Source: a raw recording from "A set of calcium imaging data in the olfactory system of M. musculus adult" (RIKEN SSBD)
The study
The authors use in vivo two-photon GCaMP imaging at several levels of the adult mouse olfactory system, comparing activity during nasal airflow and during odors at several dilutions.

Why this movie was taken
It is one trial of a concentration series (amyl acetate and ethyl hexanoate at several dilutions, plus blanks), made to compare odors and concentrations. This trial is amyl acetate 1:100 (inferred from the file label). The mouse is tracheotomized, with artificial sniffing, one cycle per 0.6 s (inferred). GCaMP3 (brighter when calcium rises) is in mitral/tufted cells of the olfactory bulb, probably dendrites in glomeruli (inferred). Both panels show the same 501 x 24 µm strip, 0.66 µm per pixel. Top: gray fluorescence, fixed contrast, lightly smoothed. Bottom: dF/F against the mean of 48-53 s, 4 µm blur: black no change, red +30%, yellow +80%, white +150% or more, blue -25%, cyan -50%. 198 frames, 0.111 s apart, each the mean of 3 scans, cover 48.0-69.8 s of a 73 s recording. Odor onset is not recorded; about 55 s is inferred from other trials; offset is not given. No motion or bleaching correction; detector offset not subtracted.

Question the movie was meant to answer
Does fluorescence along the strip change around the odor period, and if so where, when and in which direction?

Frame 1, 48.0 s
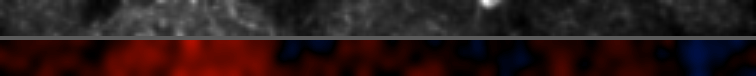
The strip probably crosses several glomeruli of the olfactory bulb, where sensory axons carrying one receptor type excite the apical dendritic tufts of mitral and tufted cells. Glutamate from those axons depolarizes the tufts, calcium enters through voltage-gated channels and NMDA receptors, and GCaMP3 brightens. Periglomerular and short-axon cells restrain this drive, so an odor can excite some glomeruli while others stay silent or are suppressed. Because the animal breathes through a tracheotomy, artificial sniffing sets nasal airflow, which can itself excite sensory neurons. Amyl acetate will test which glomeruli respond beyond that airflow-driven activity.

No odor is expected yet, but the output neurons are not uniformly quiet. One finely textured domain about 110 µm wide, the size of a glomerulus and probably a dense dendritic tuft, sits about 13% above its own 48-53 s average, while the rest of the strip stays within about 5% of baseline. This tuft is therefore probably in a transient high-calcium phase, either sniff-coupled or spontaneous; a single frame cannot separate these, or exclude a small focus shift. The compact bright body farther along, perhaps a tufted or juxtaglomerular soma, shows strong resting fluorescence without a matching rise, so its brightness alone does not indicate activity.

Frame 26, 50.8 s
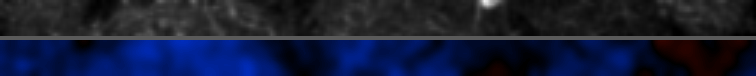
The output neurons follow the artificial sniffs, each airflow cycle producing a small calcium rise and fall rather than a sustained response. The large tuft has peaked every 0.6 s, at about 48.0, 48.6, 49.2, 49.8 and 50.3 s, swinging between roughly 12% above and 13% below its average, and is now in a trough at about 14% low. The near-end domain beside it swings in time with it by about 6-8%, and the middle domain, between the tuft and the bright soma, follows by a few hundredths of a second. Airflow probably excites sensory axons in each sniff, through mechanosensitivity of their neurons or traces of odor in the air; in other mice airflow drives some glomeruli much more than others (PMC13116878).

The far-end domain keeps the same period but lags the tuft by about 0.2 s, a third of a cycle, so it is near its peak when the tuft is low. Latencies differ among glomeruli by a similar amount in other bulbs (PMC8059884). The dendrites hold their lateral positions to about 0.1 µm, and a focus shift would not easily give each domain its own fixed delay. A trough here need not mean synaptic inhibition, because the baseline averages over peaks and troughs.

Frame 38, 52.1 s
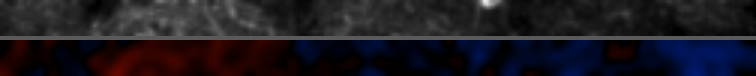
The output neurons still show no sustained response, and their calcium goes on following the sniffs. The large tuft peaks at about 10% high near 51.0 and 51.6 s, falls to 10-12% low between, and is rising into its next peak now. The spacing has matched the 0.6 s sniff cycle since the start, so this is airflow-locked activity, probably sensory axons releasing a little glutamate with each air pulse.

The far-end domain again runs behind: it peaks at about 10% near 51.2 s, roughly 0.2 s after the tuft, and is about 7% low now while the tuft is climbing. The repeated delay suggests a slower sniff latency in that glomerulus rather than opposition or inhibition between the two.

The tuft reverses within about 0.3 s, which GCaMP3 can follow in damped form: its decay constant is reported as about 150 ms at high calcium (PMC4429559). The true calcium swing in the dendrites is therefore probably larger and sharper than the fluorescence shows. Pulse- or breathing-linked focus shifts could add to it but are not needed to explain it.

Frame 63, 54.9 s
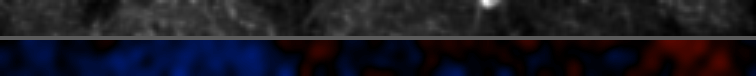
The output neurons reach the inferred odor onset still cycling with the sniffs, with no sustained response. The large tuft has peaked at about 7-12% high near 52.2, 52.8, 53.4, 54.0 and 54.7 s and fallen to 12-13% low between, with no growth or decline. At 54.0 s the tuft, the near end and the middle domain are all about 7-11% high together, which is an ordinary shared sniff peak rather than early odor drive.

The far-end domain stays about 0.2 s behind, slightly low at 54.0 s and about 5% high now while the tuft is 7% low. The delay has held for some eleven sniffs, which fits a glomerulus whose sensory axons respond later to the same air pulse. The tuft's dark borders hardly change when its interior brightens, as expected if the dendrites themselves, and not a moving edge, carry the signal. An odor response would have to break this regular rhythm or exceed swings of about 10%.

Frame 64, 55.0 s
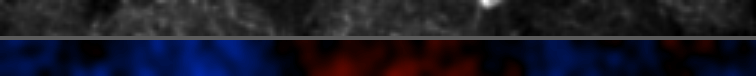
The middle glomerulus makes the first departure from the sniff rhythm. Between the large tuft and the bright soma, its dendrites go from just below baseline to about 4-5% high in this single 0.11 s step, when their regular cycle should have put them about 5% low. The change is small, but it is well outside their usual scatter of about 2%. It could mean that their sensory axons are firing early in this sniff, the first sign of amyl acetate reaching a sensitive receptor; one frame at the inferred onset cannot establish that.

The other output neurons are where the rhythm puts them. The large tuft is in its normal trough at about 9% low, the near end is about 5% low, the domains beyond the soma dip slightly, and the far end is on its usual fall from its late peak. A focus shift is therefore less likely, because it would have to lift one domain and leave its neighbours on schedule. Odor drive would be better supported if the middle domain keeps climbing past its usual sniff peak.

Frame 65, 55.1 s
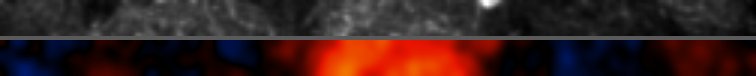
The dendrites of the middle glomerulus are now strongly excited, the first activity that clearly exceeds the sniff swings. In one 0.11 s step, their GCaMP3 signal climbs from about 5% to 36% above baseline across about 110 µm, ending near the bright soma, where airflow alone would have brought it only to about baseline. The small early rise at 55.0 s now looks like the start of this response.

Amyl acetate has probably reached sensory neurons whose receptor binds it. Their axons converge on this glomerulus, and their near-synchronous glutamate release would depolarize the mitral/tufted dendrites together, opening calcium channels and NMDA receptors throughout the tuft. The soma at its border and the process leaving it brighten in the same step, by roughly 15-20%, so that cell may belong to this glomerulus. The large tuft only makes its usual upswing to baseline and the domain beyond the soma stays near it, so the drive is selective so far; the far end, at 7%, is slightly ahead of its rhythm. In a blank trial of the series the middle glomerulus stays flat at this moment, which supports odor drive over airflow.

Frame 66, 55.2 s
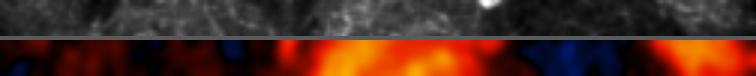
A second glomerulus has now joined the response. In one 0.11 s step, the far-end dendrites go from 7% to about 43% above baseline, well beyond their earlier swings, and their texture brightens in place. The middle glomerulus keeps climbing, from 36% to 48%. Amyl acetate probably activates several receptor types, each feeding its own glomerulus. The far end starts about 0.1 s after the middle, no longer than the delay it already showed to airflow alone, so its lag may simply be its usual sniff latency rather than a lower sensitivity to this odor.

The large tuft is only 2% high when the sniff should have lifted it to about 10%, so its airflow response may already be weakened, although one missing peak is not yet a trend. Two separated domains rising around a flat one makes a focus shift less likely. The domain beyond the soma is about 3% low, inside its ordinary range, and shows no suppression.

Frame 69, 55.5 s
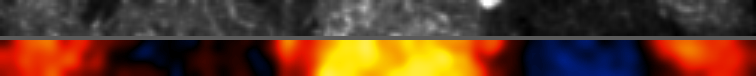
A third glomerulus has joined the response. The dendrites at the near end, beside the large tuft, climb from about 15% at 55.3 s to 36% at 55.5 s, roughly 0.2-0.3 s after the middle glomerulus. The middle glomerulus keeps filling with calcium, reaching about 79%, so glutamate drive from its sensory axons probably continues to outpace calcium clearance. The far-end dendrites instead peak at about 53% near 55.3 s and slip back to 35%, either a between-sniff trough or local inhibition cutting the drive short. Amyl acetate is thus probably evoking a different time course in each glomerulus, although all this fits within about one sniff.

The large tuft looks unresponsive, but it has lost its rhythm: it stays within 1-4% of baseline where the sniff cycle should have carried it down to about 11% low. Its sensory input may be changing, with weak odor excitation filling the trough or airflow drive weakening. The dim domain beyond the soma dips to about 7% low, no deeper than its pre-odor troughs or than in a blank trial at the same time, so this is not evidence of suppression.

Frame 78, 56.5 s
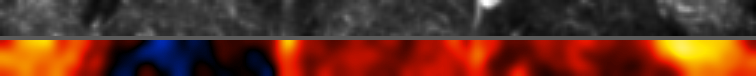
The glomeruli now diverge: the middle one loses most of its response, while the flanking ones stay excited. The middle dendrites peak at about 83% at 55.7 s, fall to 30% by 56.1 s, rebound to 43% at 56.2 s, then drop to 20%. The next sniff therefore recruits them only weakly, probably through receptor adaptation, presynaptic inhibition of sensory terminals or local feedback inhibition; the signal cannot distinguish these. The bright soma's calcium rises and falls with this glomerulus, which suggests that it is one of its cells.

The far-end dendrites instead reach about 86% at 55.9 s, dip to 48% at 56.2 s and recover to 75% by 56.4 s. With the 55.3 s peak, this spacing of about 0.55 s fits renewed drive each sniff, so the 55.5 s dip was a between-sniff trough. The near-end glomerulus builds slowly to about 53%, and a narrow neuropil band beside the middle glomerulus also stays near 40-45%.

The domain beyond the soma makes small sniff peaks of 11% and 16%, larger than before odor or in a blank trial, so it may be weakly excited. The large tuft drifts between 9% high and 2% low, with little of its former rhythm.

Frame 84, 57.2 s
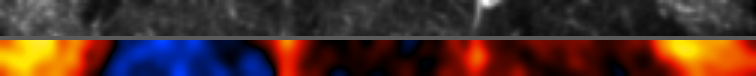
The output neurons now show opposite responses side by side: the large tuft sinks below baseline while the near-end glomerulus next to it stays excited. The tuft falls from about 3% to 12% low by 57.2 s, nearly 20% in places, and its 0.6 s rhythm has almost vanished; in a blank trial the same tuft is still cycling and 10-15% high at 57.0-57.2 s. This is odor-related suppression rather than drift. Losing the rhythm suggests that the airflow-driven input itself has failed, perhaps because amyl acetate silences those sensory neurons or their terminals are inhibited. Periglomerular or short-axon inhibition of the dendrites is an alternative, but when glutamate and calcium were imaged together in other mice, suppressed mitral/tufted calcium nearly always came with reduced glutamate (PMC8059884).

The middle dendrites rebound to only about 24% at 56.9 s, then return almost to baseline, so each sniff recruits them less. The far-end dendrites dip to 37% at 56.8 s and recover to 68% at 57.1 s, about 0.2 s behind the middle glomerulus, the same delay they showed before odor. The near-end glomerulus holds about 60-67% with little modulation, probably because its input or calcium clearance is slower.

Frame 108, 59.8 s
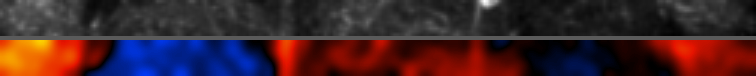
The large tuft's dendrites have now been held below baseline for about 3 s, roughly five sniffs. Their signal deepens to about 23% low at 59.1 s and is 15% low at 59.9 s, and sniffs move it by only 2-3% either way, against about 11% before odor. The sniff-driven calcium entry is therefore mostly gone, and the level lies below the old between-sniff troughs. Loss of airflow-driven sensory input, in the nose or at the axon terminals, explains both; inhibition of the dendrites could add to it. The dip ends sharply at the tuft's borders while excited neuropil flanks it, and a blank trial shows no such fall, which makes drift unlikely.

The near-end glomerulus sags slowly from about 70% to 48%, suggesting gradual adaptation. The far-end dendrites answer every sniff, with peaks easing from 59% at 57.7 s to 49% at 59.4 s and troughs near 20-30%, so the odor still drives them, a little more weakly each time. The middle dendrites swing only between about 5% low and 13% high, close to their pre-odor range. They peak when the far end is low, in keeping with the far end's constant 0.2 s delay.

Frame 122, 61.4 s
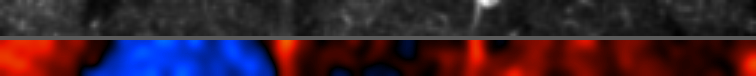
The far-end glomerulus now stops responding: its dendrites answer two more sniffs, peaking at about 50% at 60.1 s and 44% at 60.7 s, then fall to 18% by 61.0 s. When another peak is due, near 61.2 s, only a faint shoulder of 13-14% appears, and they are at 5% by 61.4 s. Losing a whole sniff response is more abrupt than the earlier gradual weakening, so amyl acetate has probably been cut off around 61 s; sudden adaptation is a weaker alternative. A small patch at its outer edge stays near 25-30% high.

The near-end dendrites decline smoothly from about 40% to 25%, consistent with calcium clearing as drive wanes. The middle glomerulus still answers each sniff, and its peaks edge up from 14% to 18%, so airflow probably continues. The domain beyond the soma makes one larger peak of 16% at 61.3 s, a small response as the far end shuts down.

The large tuft stays low, but its swing grows: 11% low at 61.1 s, 22% low at 61.4 s. Its suppression outlasts the far-end excitation, while sniff input may be starting to return. The thin process leaving the bright soma holds about 20-33% high, probably calcium in that cell's dendrite.

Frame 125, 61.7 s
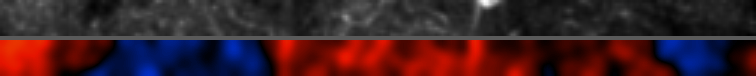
The large tuft's dendrites recover a clear sniff response while their mean calcium stays low. Their signal is 20-23% low up to 61.5 s, then rises in one 0.11 s step to 10% low and holds at about 8% low at 61.7-61.8 s. This 15-point swing is roughly twice those seen during most of the suppression, though smaller than the 24 points or so before odor. Airflow-driven sensory input has therefore probably begun to return, as odor leaves the sensory neurons or inhibition of their terminals eases. The middle glomerulus follows one frame later, from just below baseline to about 19% high, already above its pre-odor peaks of 10%, so the same sniff excites both.

The far-end dendrites move the opposite way, to about 7% low, and the excited patch at their outer edge fades from 20% to 9%. This fits loss of odor drive. In a blank trial, the domains that shifted when the odor period began also return toward their earlier levels near 62 s, so the delivered air probably switches back at about this time. The near-end glomerulus is still about 22-29% high, clearing slowly.

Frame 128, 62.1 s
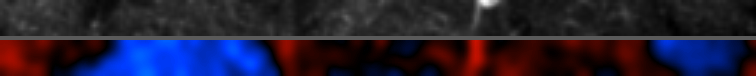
The large tuft finishes its sniff response and sinks back, from about 8% low to 23% low by 62.1 s, so sniffs move its calcium again but on a still-lowered level. The middle glomerulus falls with it, from 19% high to near baseline. Their shared rise and smooth 0.3-0.4 s decline fit one sniff response followed by calcium clearance. Airflow input therefore probably reaches the large tuft again after being nearly abolished during the odor, while its mean calcium has not recovered. Reduced tonic firing of its sensory neurons, or lingering inhibition, could hold the mean down.

The far-end dendrites stay about 9-11% low, with no peak at 61.8-61.9 s when one was due. A second missed sniff strengthens the case that odor drive has ended. In a blank trial these dendrites return to about baseline by 62.1 s, so the dip here is probably a post-odor effect rather than the effect of switching air. The near-end glomerulus drops from about 22% to 9%, faster than before, as its remaining drive fades. The bright soma's process falls from about 30% to 20%, in step with the middle glomerulus.

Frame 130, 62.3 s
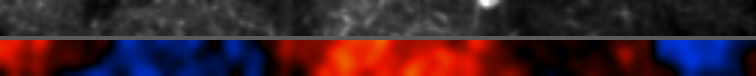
The middle glomerulus answers this sniff much more strongly than the last. Its dendrites go from near baseline at 62.1 s and 6% at 62.2 s to about 31% high at 62.3 s across about 110 µm, almost as steep a step as at 55.1 s. The rise comes about 0.6 s after the 61.8 s peak, so a sniff triggers it, and it continues a trend: the preceding sniff peaks were about 14, 18 and 19%. If odor has ended, its sensory axons may be escaping adaptation or presynaptic inhibition, making airflow or residual odor more effective; an off-response is also possible. A blank trial shows no rise here at this time, so the air switch alone does not cause it. The soma's process brightens with the glomerulus, as expected if that cell shares its input.

The large tuft rises in the same sniff but only to about 8% low, again a response on a lowered level. The far end stays about 14% low, so the renewed drive is selective. The near-end dendrites are at about 14% after 9% at the last trough, a small sniff ripple on their continuing decline.

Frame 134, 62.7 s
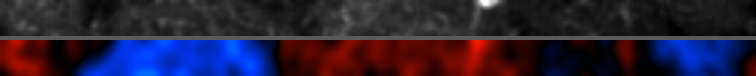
The middle glomerulus completes its stronger response as one sniff transient: its dendrites peak at about 42% at 62.4 s, then fall together to 35%, 22% and finally 12% at 62.8 s. The smooth decline fits glutamate drive ending and calcium being cleared, and the trough is slightly higher than the one before. Whether this glomerulus keeps gaining sensitivity depends on the next sniff, due almost at once.

The large tuft turns down slightly earlier, sinking from about 12% low to 22% low by 62.7 s. This is no deeper than its previous trough, so a sniff response decaying onto the suppressed level explains it without extra inhibition from the middle glomerulus. The far-end dendrites stay about 10-14% low with almost no sniff modulation, which makes post-odor suppression or lost input more likely.

The near-end dendrites are down to about 10%, close to baseline, so their odor-driven calcium has largely cleared. The soma's process peaks at 37% with the glomerulus and falls to about 22%, sharing its timing but keeping a higher residual calcium.

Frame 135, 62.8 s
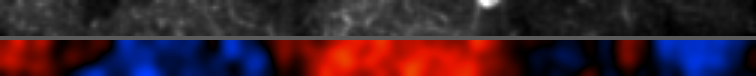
The middle glomerulus answers the next sniff, so its renewed response at 62.3 s was not a one-off. In one 0.11 s step its dendrites climb from about 12% to 29% above baseline across most of their width, about 0.55 s after the previous steep rise. Sensory axons are probably releasing glutamate onto this tuft again with each sniff. This favours regained sensitivity to airflow or residual odor over a single off-response. Stronger airflow is unlikely, because it should enlarge the sniff swings of the other glomeruli too, and the peak is still to come.

The large tuft rises in the same step, from about 22% to 10% low, a swing no larger than in the last two cycles. Sniff-driven calcium entry still rides on a lowered mean, so this is not full recovery. The far-end dendrites stay about 15% low, so the shared rise is selective and a uniform focus shift is unlikely. The near-end dendrites gain only slightly, to about 13%.

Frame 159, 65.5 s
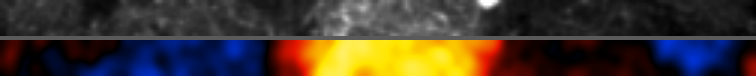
The middle glomerulus is now in a second, growing response, as strong as its first. Its sniff peaks climb from 54% at 63.0 s through 70% and 79% to about 85% at 64.9 and 65.4 s, while its troughs rise from 28% to about 46%. Each sniff probably adds calcium before the last load clears, on top of stronger drive per sniff, since the swing also reaches about 40 points against 15 or so before odor. Airflow alone would not explain this: in a blank trial the glomerulus stays flat. Its sensory neurons may be recovering from adaptation and answering residual odor, or rebounding as odor clears; release from inhibition is an alternative. Depolarization block by concentrated odor is possible, but a trial with amyl acetate 27 times more dilute shows nearly the same fading and regrowth, so an effect of very high concentration is less likely.

The large tuft swings every sniff between about 5% and 20% low, and the far end stays 10-15% low with little modulation, so the regrowth is selective. The near-end dendrites cycle between about 2% below baseline and 11% above, back to their airflow response as their odor-driven calcium clears.

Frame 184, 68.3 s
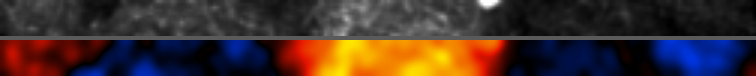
The middle glomerulus has stopped growing its post-odor response and now repeats it with every sniff. Its dendrites swing between about 46% and 85% above baseline each 0.6 s, with peaks and troughs that hardly change, and never reach baseline. Six seconds of renewed drive makes a brief off-response unlikely. Sensory axons are probably still releasing glutamate each sniff, through residual odor or returning firing, which the signal cannot separate. The bright soma near its border stays elevated as well.

The large tuft rises and falls almost in step with it, peaking about 3-5% low and dipping to about 20% low. Its swing is about three quarters of its pre-odor size, so its airflow response is mostly back while its mean remains lowered. The shared timing argues against the middle glomerulus strongly inhibiting it. The far-end dendrites stay about 9-16% low with only a faint rhythm, weaker than before odor. The same domain is only about 4% low in a blank trial, so bleaching is not the main cause and suppression or lost input is more likely. The near-end dendrites cycle between about 3% below and 14% above baseline, close to their resting range.

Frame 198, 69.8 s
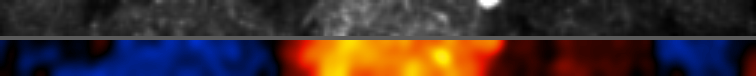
The middle glomerulus ends the movie still strongly excited and locked to the sniffs. Its dendrites peak at about 80-86% above baseline at 68.5, 69.1 and 69.6 s and fall to about 43-50% between, the 0.6 s cycle. Each airflow pulse probably releases more glutamate before the previous calcium load clears, sustaining the high level.

The large tuft cycles in step: its last three peaks just reach baseline, while troughs stay about 17% low. Its swing is nearly as large as before odor and its mean has climbed from about 15% to 8% low since 62 s, close to the slight fall seen in a blank trial, so its airflow response has largely recovered. The domain beyond the soma stays near baseline, with one larger last beat of about 13%.

The far-end dendrites remain about 6-14% low with little sniff modulation, and the near-end ones cycle around baseline as before odor. Amyl acetate thus probably leaves lasting, glomerulus-specific effects: renewed excitation, near recovery, persistent depression or simple return. Without the odor offset time, residual odor and rebound cannot be separated.

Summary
Sensory axons carrying one receptor type converge on each glomerulus and release glutamate onto mitral/tufted dendrites, where calcium entry brightens GCaMP3; periglomerular and short-axon cells can restrain this. Before the inferred odor onset (48-55 s), the dendrites cycled with the 0.6 s sniffs, by about 11% either way in the large tuft and 5-6% elsewhere, and the far end lagged the tuft by 0.2 s. The middle glomerulus rose steeply at 55.1 s, the far end at 55.2 s and the near end from 55.3 s, so amyl acetate probably drove several receptor inputs with different latencies. The middle response peaked near 83% at 55.7 s and faded by 57.2 s, whereas the far end followed successive sniffs until about 61 s and the near end declined slowly. The large tuft lost most of its sniff rhythm from 55.2 s and sank to about 15-23% low from 57.5 s, probably through reduced sensory input or inhibition; its rhythm returned from about 61.5 s. The middle glomerulus regrew sniff by sniff from 62.3 s to peaks of about 85%, which it kept to the end. The large tuft largely recovered, while the far end stayed low.

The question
Yes: fluorescence changes around the inferred odor period, differently in each glomerulus. The middle (55.1 s), far-end (55.2 s) and near-end (55.3-55.5 s) domains increase well beyond their pre-odor swings, to about 83%, 86% and 70%. The large tuft decreases, to 12% low at 57.2 s and about 23% low at most, and still averages 8% low at the end. The middle domain rises again from 62.3 s and stays high to 69.8 s, while the far end is about 12% low.

The movie answers where, when and in which direction clearly, and companion trials help with cause. In the blank the middle stays flat and the near end and tuft keep cycling, so the three large rises, the tuft's suppression and the middle's second rise are probably odor effects. The far end and tuft shift slightly even in the blank, about 10-15% down and 5% up between roughly 55.5 and 61.9 s, probably from a change in delivered air; this suggests odor offset near 61-62 s. There is only one blank here, and onset and offset remain inferred.

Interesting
1. The first glomerulus to respond fades within about 2 s, then regrows from 62.3 s. Amyl acetate 27 times more dilute gives nearly the same sequence, so depolarization block by concentrated odor is less likely; recovery from adaptation with residual odor, rebound, or release from inhibition remain. Confidence is high in the second response, low in its cause. Image sensory axon terminals across dilutions with odor timing recorded by a photoionization detector.

2. The large tuft loses its sniff-locked calcium during odor, from about 11% to 2-3% amplitude, and its mean sinks; the rhythm returns about when the odor probably ends, before the mean does. This points to lost airflow-driven input more than inhibition that spares phasic drive, in line with paired glutamate and calcium imaging in other mice (PMC8059884). Confidence is high in the suppression, moderate in the mechanism. Image sensory terminals of this glomerulus, and locally block GABA receptors.

3. The far end flips from sniff-following excitation to about 12% low with little rhythm, lasting to the end. A similar drop follows ethyl hexanoate 1:2700, which hardly excites this glomerulus, so prior excitation seems unnecessary; the blank ends only about 4% low, so bleaching explains little. Confidence is moderate. Repeat blank trials, record for longer, and pause the airflow.

